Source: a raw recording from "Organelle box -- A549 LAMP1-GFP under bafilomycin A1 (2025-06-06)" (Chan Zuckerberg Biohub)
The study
Live A549 human lung adenocarcinoma cells, GFP-tagged at the endogenous LAMP1 gene, were given bafilomycin A1 (5 or 50 nM), a drug that blocks lysosomal acidification, or the vehicle DMSO. Imaging on a spinning-disk confocal started about 3 h or about 20 h after treatment. There are six conditions, one well each, nine fields per well.

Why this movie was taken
It is one field of well 03, uninfected cells given 50 nM bafilomycin A1 20 h before the first frame. Vehicle, lower-dose and 3 h wells are there for comparison. Top left: LAMP1-GFP (lysosome marker). Top right: brightfield, one plane. Bottom left: nuclear stain. Bottom right: merge, GFP green and nuclei magenta. Only 4 frames, at 20, 21.65, 22.65 and 23.65 h after treatment; 0.349 µm per pixel. There is no frame before the drug, and cells can move, divide or detach unseen between frames. GFP is a maximum projection that may not span the full cell depth. Fluorescence is reduced in size, with gamma 0.7 and fixed contrast; the brightest parts can saturate. Bleaching, drift and focus are uncorrected. Fields of one well may overlap and are not independent replicates. The field was not chosen for what it shows.

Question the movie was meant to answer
What do the distribution and appearance of LAMP1-GFP, and the cells themselves, look like from 20 to about 24 h in 50 nM bafilomycin A1, and do they change over that time?

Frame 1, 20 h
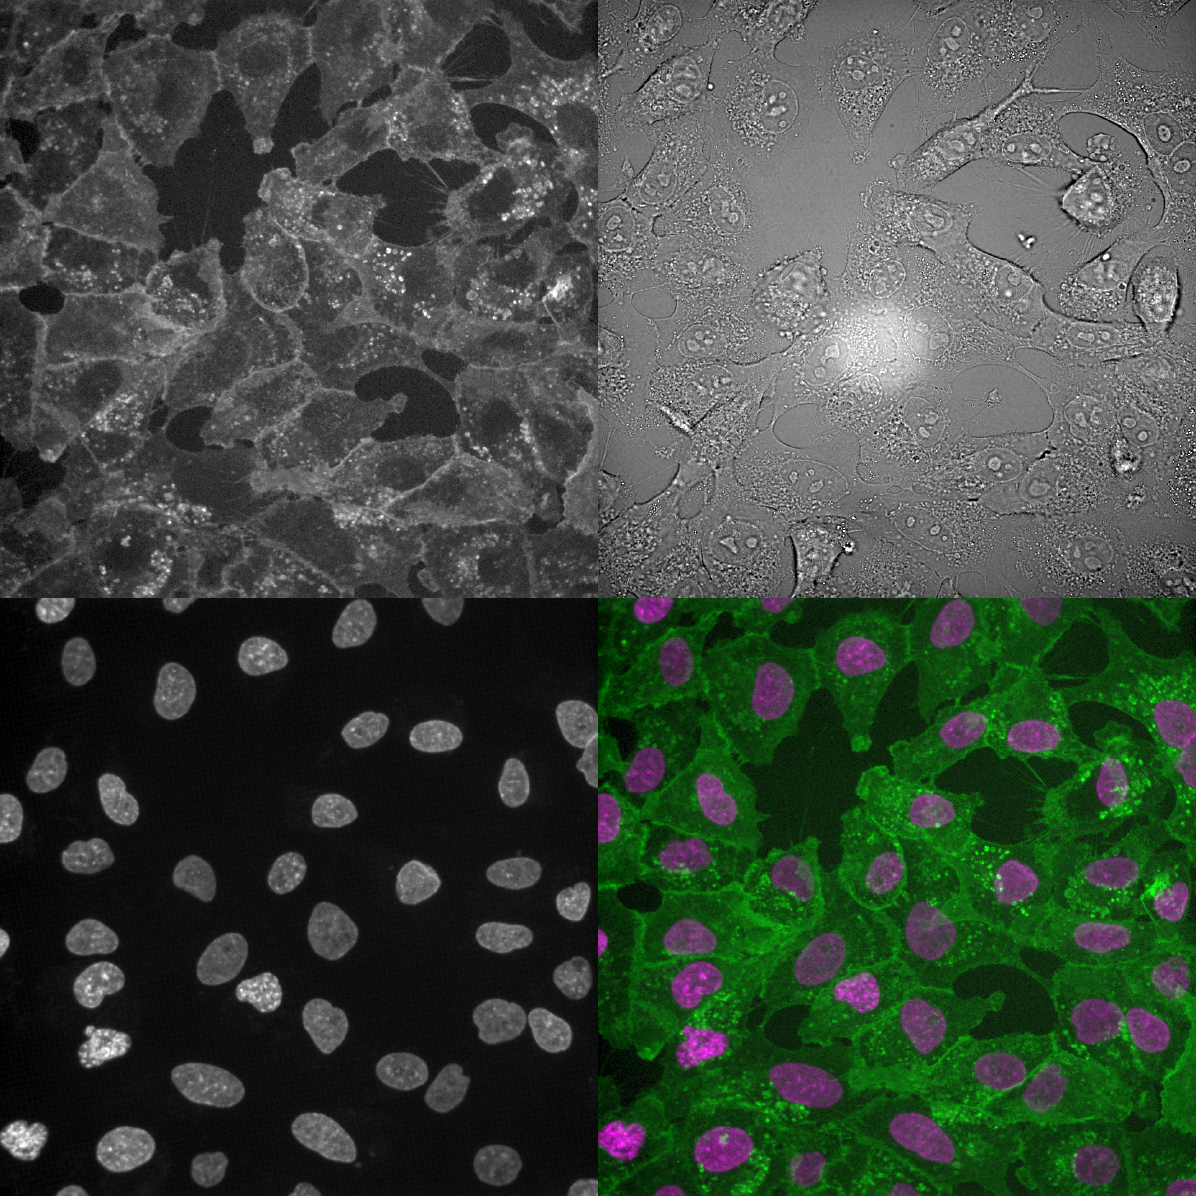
These A549 cells form a patchy epithelial sheet in which LAMP1-GFP, expressed from its own gene, reports where a major lysosomal membrane glycoprotein resides. Newly made LAMP1 travels from the Golgi to late endosomes and lysosomes, much of it by way of the plasma membrane and re-endocytosis (PMC13193097), and the V-ATPase pumps protons into these compartments so that their hydrolases can work. Bafilomycin A1 blocks that pump. In A549 cells it lets LC3-II build up over 24 h, as autophagosomes go uncleared (PMC7189491), and in PC-3 cells V-ATPase inhibitors make LAMP1 compartments larger and more numerous (PMC5703614). The movie asks what 20 h of this block has done and whether the state still changes.

Now LAMP1 occupies two pools: puncta, coarse and clustered near the nucleus in some cells but sparse and fine in others, and a sheet-like signal that outlines cell borders and thin protrusions, so much of it is probably at the plasma membrane. A vehicle field at the same hour looks different: compact juxtanuclear clusters dominate, and the signal between puncta around the nucleus is roughly half as strong. The 50 nM cells at 3 h look more like vehicle. This makes a slow, drug-linked shift toward the surface plausible, through lysosomal exocytosis or slowed retrieval, but with one well per condition and more cells crowded into this field it is not proven. The cytoplasm is densely granular, though vehicle cells are granular too, so this alone does not show vesicle build-up.

Most cells remain spread with smooth oval nuclei and clear nucleoli. One cell left of centre is already compact, with small blebs around its margin. A few nuclei are lobed with bright, clumped chromatin, one carrying a small attached body, possibly from stress or early death, though early mitotic condensation is not excluded.

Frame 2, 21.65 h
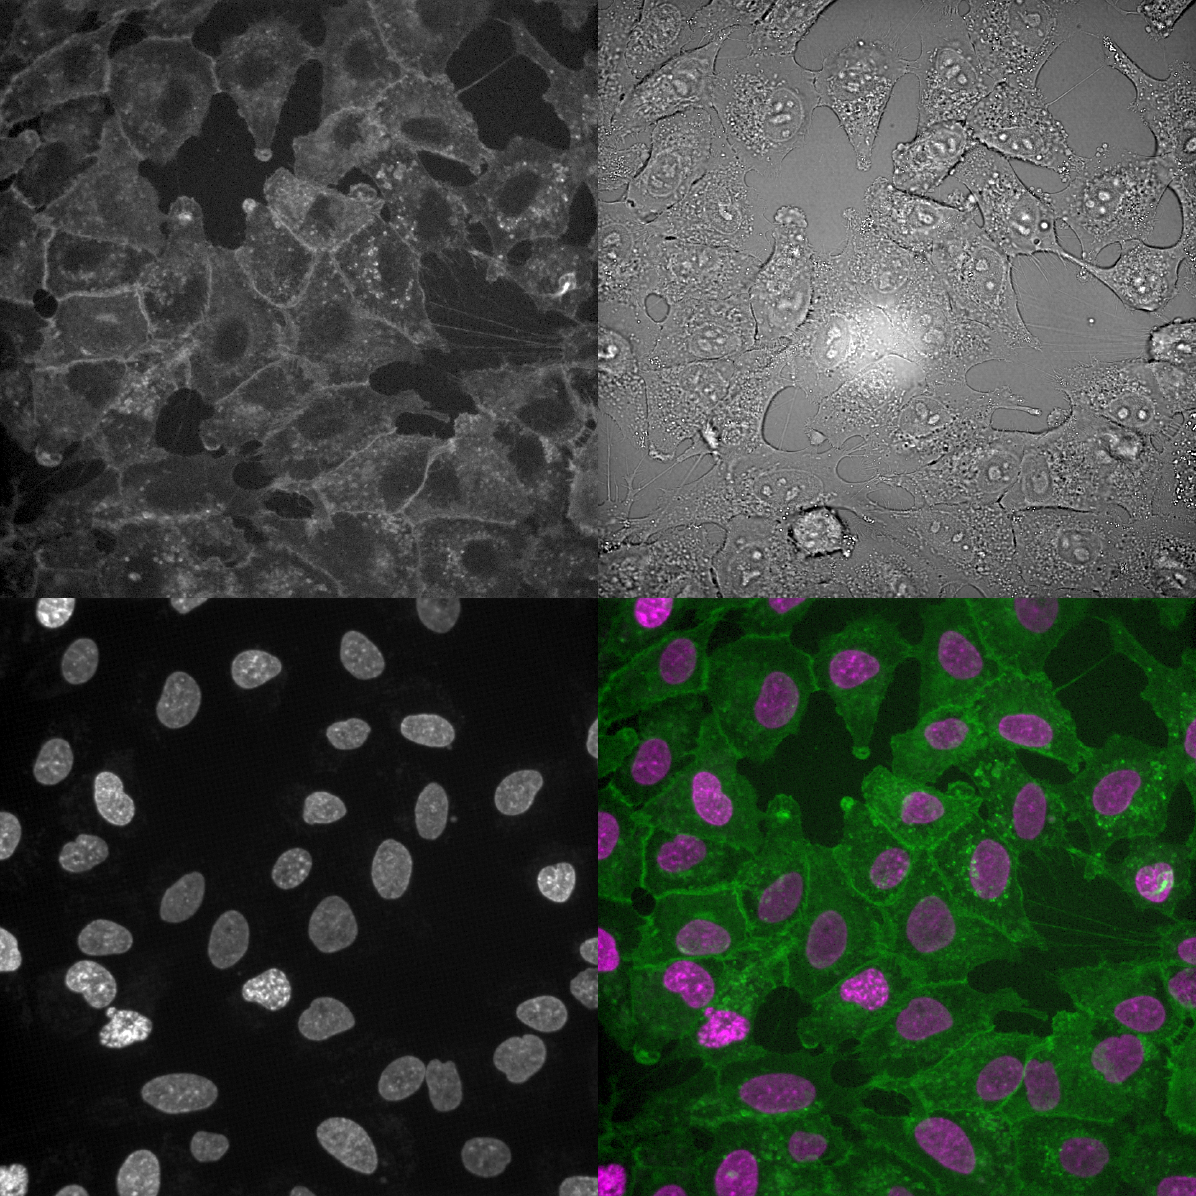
LAMP1-GFP now shows less punctate signal: the brightest puncta stand about 40% less above their surroundings and the coarse clusters around many nuclei are fewer, while cell borders dim only by about a fifth and stay outlined. Fusion of lysosomes with the plasma membrane would feed the borders, so their slight loss gives it no support. Puncta fade by a similar fraction over the same interval in a vehicle field, so most of the decline probably comes from bleaching, a shift in projection depth or another cause common to both wells, and a bafilomycin-driven loss of lysosomal LAMP1 is unsupported. The cytoplasm stays granular.

The cells remain motile after a day of V-ATPase block. On the right, they have rearranged: one earlier gap has been filled by neighbours while another opens below it, crossed by fine, LAMP1-positive strands, probably retraction fibres, and one cell draws out a long tail. Left of centre, the cell that was compact and blebbing has elongated and pushes a lobed protrusion into the open space. Its adhesion and actomyosin machinery evidently still works. Near the bottom, one cell that was already thick-edged has drawn into a compact, refractile body, suggesting retraction or weakening adhesion.

The brightly clumped, lobed nuclei near the lower left persist without forming metaphase plates or fragmenting. This weakens my early-mitosis alternative and favours a lasting chromatin abnormality over rapid apoptosis.

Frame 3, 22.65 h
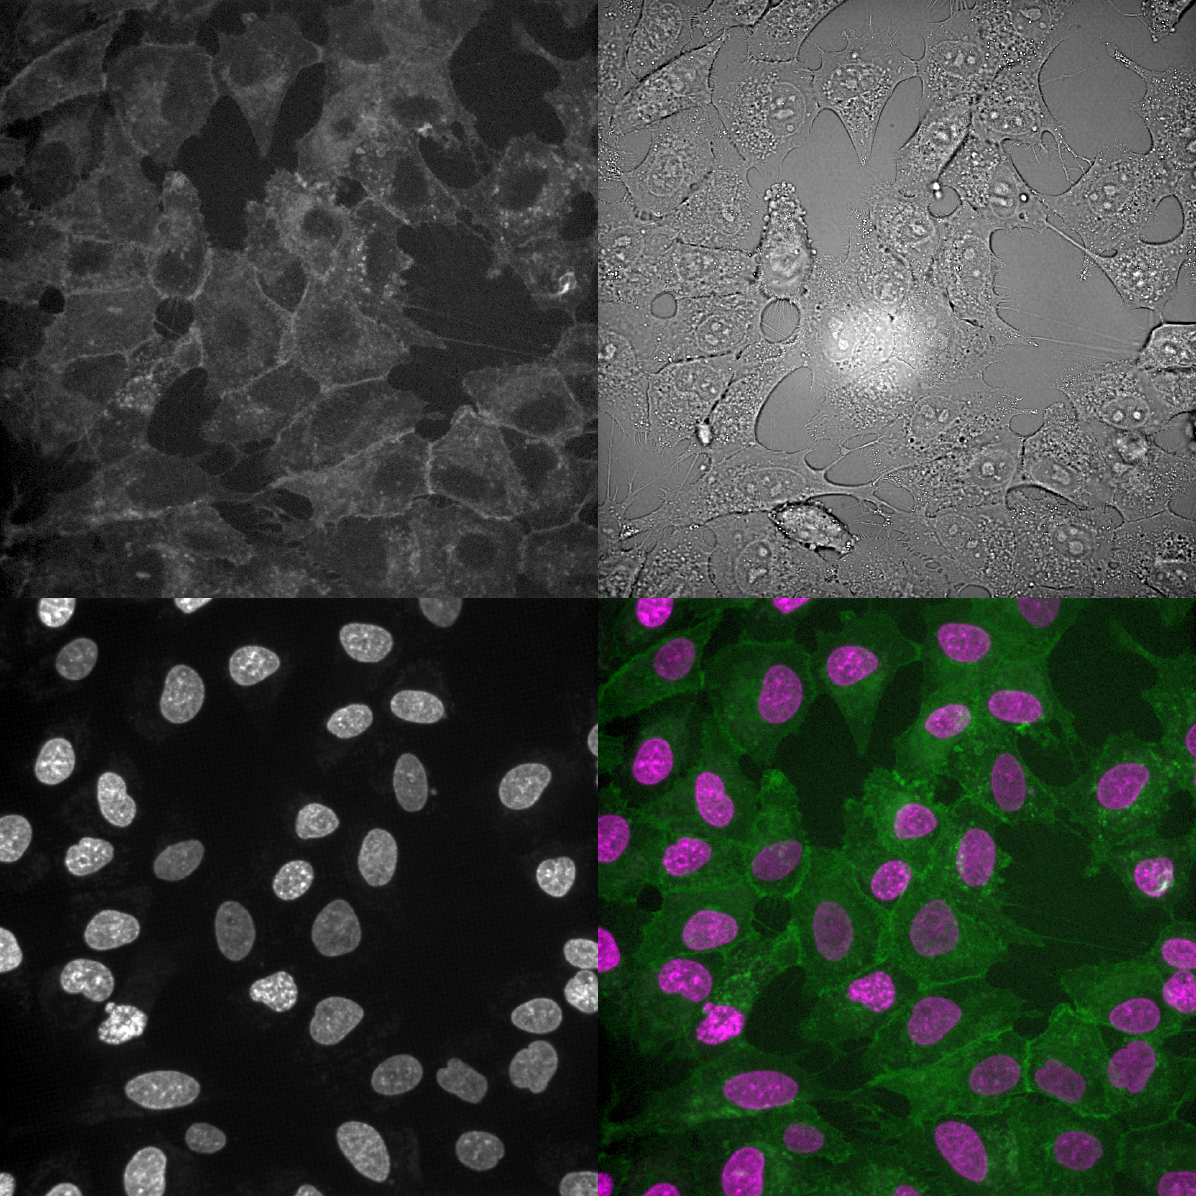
The cells keep remodelling their contacts, and this hour looks more like uneven contraction than collapse of the sheet. The gap on the right widens and fewer fibres cross it, and a round opening appears among cells left of centre, spanned by fine fibres. Just above it, the cell that was compact and blebbing at 20 h and had then stretched out now narrows into a refractile column with blebs along its edges and tip. It seems to be cycling between spreading and cortical contraction. The compact cell near the bottom has instead elongated, so my weakening-adhesion reading now looks doubtful; it may be trying to respread.

LAMP1-GFP dims further, and cell borders now lose about a third of their contrast, slightly more than the puncta do. That is hard to reconcile with simple transfer from lysosomes to the surface, which should maintain or strengthen the borders, and favours bleaching, focal shift or general loss of LAMP1. A few juxtanuclear clusters and one intense structure over a nucleus on the right persist.

Many nuclei stain more brightly without shrinking, and they do so unevenly: some roughly double while close neighbours hardly change. A field-wide focus shift would not pick out single cells, so cell-to-cell differences in uptake or export of the dye are more likely, and chromatin condensation is not needed to explain it. Vehicle nuclei brighten too. The clumped, lobed nuclei still neither divide nor fragment.

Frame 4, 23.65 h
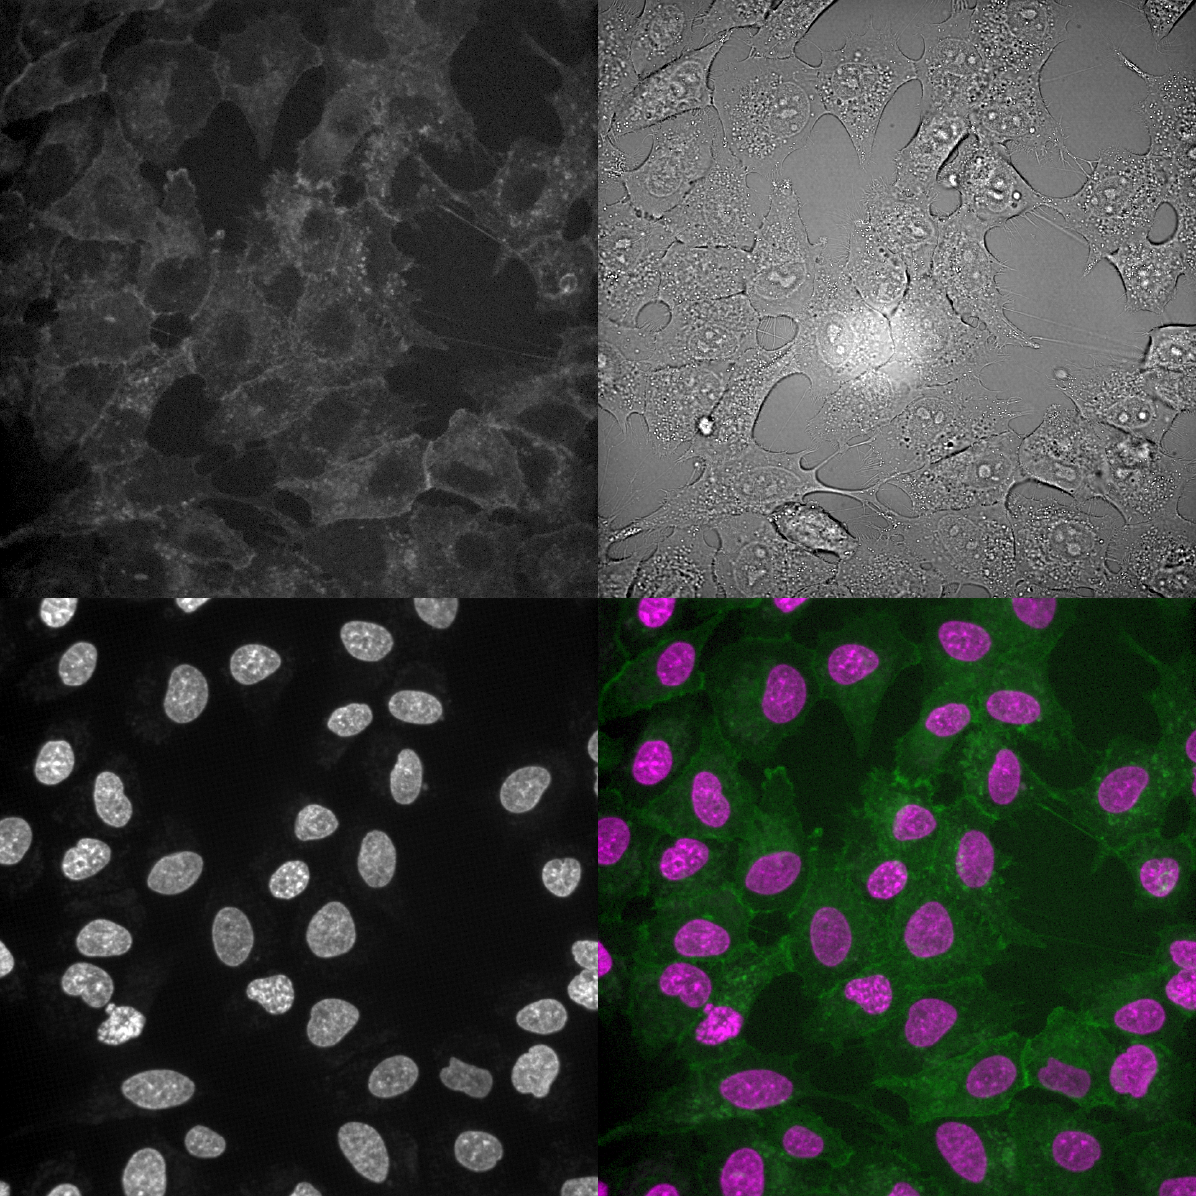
The cells' contractions prove partly reversible. The refractile column left of centre has flattened and respread, keeping only a narrow spiky tip, and its nucleus is broader; its adhesion and cytoskeleton evidently still recover after nearly 24 h of drug. Meanwhile a cell bordering the right-hand gap has rounded up and become more refractile, its nucleus narrower and indented. The thick process spanning to its neighbour is gone, replaced by straight LAMP1-positive strands, probably retraction fibres left as tension pulled the two apart. The compact cell near the bottom has not respread, so my suggestion that it was trying to is unsupported.

LAMP1-GFP fades further at borders, while fine puncta persist, notably in the cells beside the gap. Vehicle wells fade as well, so this late dimming cannot be read as a bafilomycin effect; bleaching is the simplest cause, and loss of LAMP1 stays possible. More nuclei that had lagged now brighten, fitting gradual dye entry.

No nucleus has divided or fragmented, including the clumped ones, and almost every cell is still spread. In a 20 h vehicle field followed over the same hours, most cells have by now rounded, with large blebs and shrunken nuclei. Contraction and blebbing therefore need no bafilomycin; light exposure or another culture stress is a likely cause, and this sheet withstands it better than that vehicle field does.

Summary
LAMP1 normally reaches late endosomes and lysosomes from the Golgi, much of it by way of the cell surface. Bafilomycin A1 stops the V-ATPase from acidifying these compartments, which in A549 cells leads to LC3-II build-up over a day (PMC7189491). At 20 h, these cells carry LAMP1-GFP in puncta, coarse and juxtanuclear in some cells, and along cell borders and protrusions, where it is probably at the plasma membrane. By 21.65 h the brightest puncta have lost about 40% of their contrast while borders lose about a fifth; in the next hour borders lose about a third, and by 23.65 h scattered fine puncta and faint borders remain. The cytoplasm stays granular throughout, so the vesicles have evidently not disappeared with the GFP signal.

The sheet remains mechanically active. On the right, one gap is filled as another opens by 21.65 h and widens by 22.65 h, crossed by LAMP1-positive strands. One cell is compact and blebbing at 20 h, stretches out, contracts into a refractile column at 22.65 h and respreads by 23.65 h, while a cell bordering the gap rounds up. Most nuclei stay oval and stain more brightly, each at its own time, and I see no cell disintegrating.

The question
The movie answers this partly. The cells look mostly spread, granular and motile, with local contraction and a few abnormal nuclei. LAMP1-GFP appears as puncta plus a border pool, clearest at 20 h. Over time puncta dim first, then borders more strongly. Vehicle fields fade too, by a similar fraction in the first interval for puncta, so the fading is mainly shared bleaching, depth shift or stress rather than a bafilomycin response. Border dimming also argues against simple transfer to the surface during the movie.

The starting pattern is a better candidate drug effect. In a vehicle field at 20 h, LAMP1 is mainly compact and juxtanuclear, and the signal between puncta around nuclei is about half that in two fields of this well; the 50 nM well at 3 h resembles vehicle more, and 5 nM at 20 h lies between. Bafilomycin slows, but does not block, receptor passage from early endosomes to LAMP1 compartments in A549 cells (PMC12563051), so slowed retrieval of surface LAMP1 is a reasonable guess. One well per condition and higher cell density here keep it unproven. Contraction and blebbing are not specific to the drug: about half the cells in the 20 h vehicle field round and bleb by 22.65 h, and most by 23.65 h, which probably reflects light or culture stress and makes that field a poor healthy baseline.

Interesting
1. A few nuclei keep bright, clumped chromatin for over 3.5 h. One at lower left has a small attached body in all four frames, possibly a bleb or micronucleus. Lobed nuclei also occur in vehicle, but I saw none this densely clumped in the 20 h vehicle field at its start. Senescence-associated heterochromatin foci, condensed DNA-dense spots seen in senescent human cells (PMC3223162), are one guess. H3K9me3, lamin, cGAS and γH2AX staining, with counts against vehicle, would test this and envelope or DNA damage.

2. One cell on the right keeps an intense, curved LAMP1 structure, beside its nucleus at 20 h and overlying it from 21.65 h, when a ring can already be seen. It could be a swollen or clustered degradative compartment, or an engulfed body. Its persistence is fairly certain, its identity a guess. Confocal stacks with LC3 and cargo markers, or correlative electron microscopy, would tell.

3. The treated sheet stays spread while most cells in the 20 h vehicle field round up under the same imaging schedule. Denser contacts, well position or a real protective effect of lowered lysosomal activity could explain it, and confidence is low with one field each. Replicate wells matched for density, with and without illumination, would decide. I also recognise no mitotic figures or new daughter pairs here, but the 20 h vehicle field shows none either, so slowed proliferation cannot be assigned to the drug; bafilomycin does lower mTORC1 signalling in A549 cells (PMC7189491), so EdU labelling beside vehicle is worth doing.

